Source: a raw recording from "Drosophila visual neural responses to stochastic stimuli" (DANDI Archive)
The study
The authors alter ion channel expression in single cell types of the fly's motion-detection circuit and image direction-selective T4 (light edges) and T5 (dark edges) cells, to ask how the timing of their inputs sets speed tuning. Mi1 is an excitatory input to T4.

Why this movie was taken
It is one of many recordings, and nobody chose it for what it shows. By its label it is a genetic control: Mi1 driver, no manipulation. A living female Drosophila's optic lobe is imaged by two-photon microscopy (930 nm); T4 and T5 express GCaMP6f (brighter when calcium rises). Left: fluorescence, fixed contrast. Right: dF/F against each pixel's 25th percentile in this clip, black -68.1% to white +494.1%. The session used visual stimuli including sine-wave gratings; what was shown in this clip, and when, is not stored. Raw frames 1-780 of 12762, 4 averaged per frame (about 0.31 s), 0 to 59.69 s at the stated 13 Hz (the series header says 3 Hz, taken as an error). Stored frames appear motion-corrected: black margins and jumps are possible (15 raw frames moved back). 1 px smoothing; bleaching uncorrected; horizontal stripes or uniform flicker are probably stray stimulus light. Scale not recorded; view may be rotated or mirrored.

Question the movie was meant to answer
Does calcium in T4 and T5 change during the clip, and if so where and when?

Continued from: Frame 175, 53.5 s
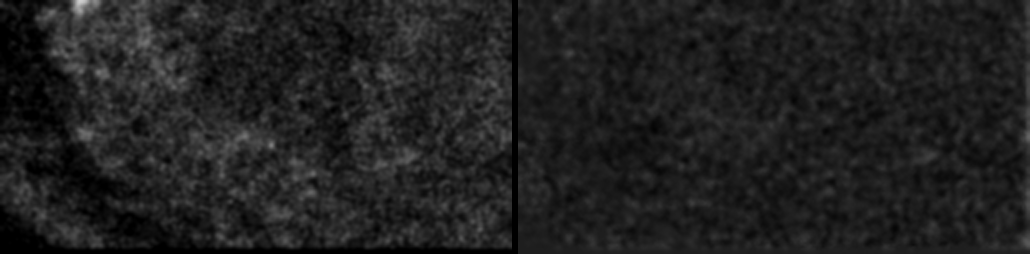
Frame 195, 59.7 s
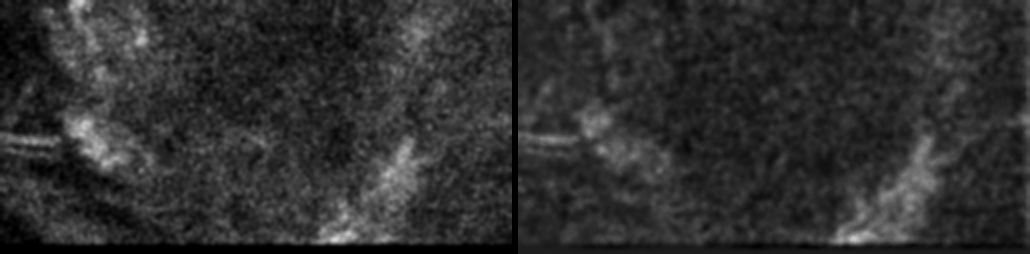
T4 and T5 processes respond again after a quiet spell, in a pattern that largely repeats 8.0–10.5 s. Calcium stays near baseline to 55.7 s, then rises from 56.3 s across the gap and in the lower neuropil. Over the next second activity spreads outward to the lower margin and an intense beaded strip in the upper far field. That strip dims by 58.8 s, fine oblique processes join near the lower margin and now form a dense band. The strip and the upper spot follow the earlier order, so this is probably the same stimulus returning after about 49 s rather than a third complete outward crossing.

The entry-zone arbors and fibres have just brightened together. At 10.2–10.5 s the same rise opened an outward sweep, so another may be starting.

Across the clip, the neuropil across the gap was strongly active at 11.4 and 35.1 s, in crossings of opposite direction, and silent in those at 24 and 47 s. Stray light rose around the first pair and fell around the second. Bright edges driving T4 dendrites in the innermost medulla would explain this, with dark edges driving only T5 in the other crossings, but without stimulus records it remains an inference.

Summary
T4 and T5 detect light- and dark-edge motion by combining differently timed inputs from neighbouring visual columns; Mi1 excites T4. In this driver-only control, brief calcium responses crossed the neuropil. Activity moved away from the gap at about 10.2–14.8 s and 22.8–26.5 s, and toward it at 32.3–35.7 s and 45.8–48 s. Each crossing took about 2 to 5 s, with local groups of processes rising and often fading within about a second. Weaker, less clearly travelling responses came at 0.3–1.2 s, 8.0–9.8 s and from 56.3 s; the last largely repeats the 8–10.5 s pattern.

Responses fall at similar times in three other flies' recordings from this dataset, so a shared visual stimulus very probably drives them. With retinotopic arbors, alternating bright and dark edges moving in two directions are the likeliest explanation. Entry-zone processes beside the gap showed slower signals that stayed in place, at 14.8–20 s and about 36–45 s, with brief rises at 21.2–21.8 and 28.6 s and another starting at 59.7 s. A slow, nearly uniform background rise at about 12–22 and 36–46 s is probably stimulus light, not calcium.

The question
Partly answered. Calcium in T4/T5 processes clearly changes, locally and repeatedly. The frames at 11.1–12.3, 23.1–24.9, 32.6–35.4 and 45.8–47.7 s show it best: activity is handed from one site to the next while landmarks move much less. At 46.2 s the far field is active, at 34.5 s mainly the mid-neuropil with the lower strip, at 20.0 s only the entry zone, and at 59.7 s both the entry zone and the far lower margin.

The movie cannot directly separate T4 from T5, identify the lobula plate layers, or say exactly what was shown. It therefore does not demonstrate direction selectivity or speed tuning.

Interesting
1. Neuropil across the gap was strongly active in the crossings at 11 and 35 s but silent at 24 and 47 s, although the broad field answered all four. The equivalent band does the same in two other control flies. T4 dendrites lie in the innermost medulla and T4 carries bright-edge signals [PMC5435463], so this band is probably medulla and the silent crossings dark edges seen by T5. Background light rising near 11 and 34 s and falling near 24 and 47 s agrees. I am fairly confident of the pattern, less of the anatomy. Logged edges of known polarity would test it.

2. Both arbor zones reversed their order together: the band across the gap was activated in opposite sequence at 11 and 35 s, as was the broad field. Matched retinotopic maps would explain this. Opposite-preferring subtypes may intermingle here, or the same cells may answer both directions; subtype-specific GCaMP would test that.

3. Long entry-zone signals followed the two probable bright-edge crossings, but only a brief rise followed 24 s and none followed 47 s. Fibres and arbors changed together while landmarks elsewhere kept their pattern, so I favour real calcium over focus. Prolonged input or slow clearance could sustain it. Volumetric imaging with a calcium-insensitive marker and logged stimuli would help.

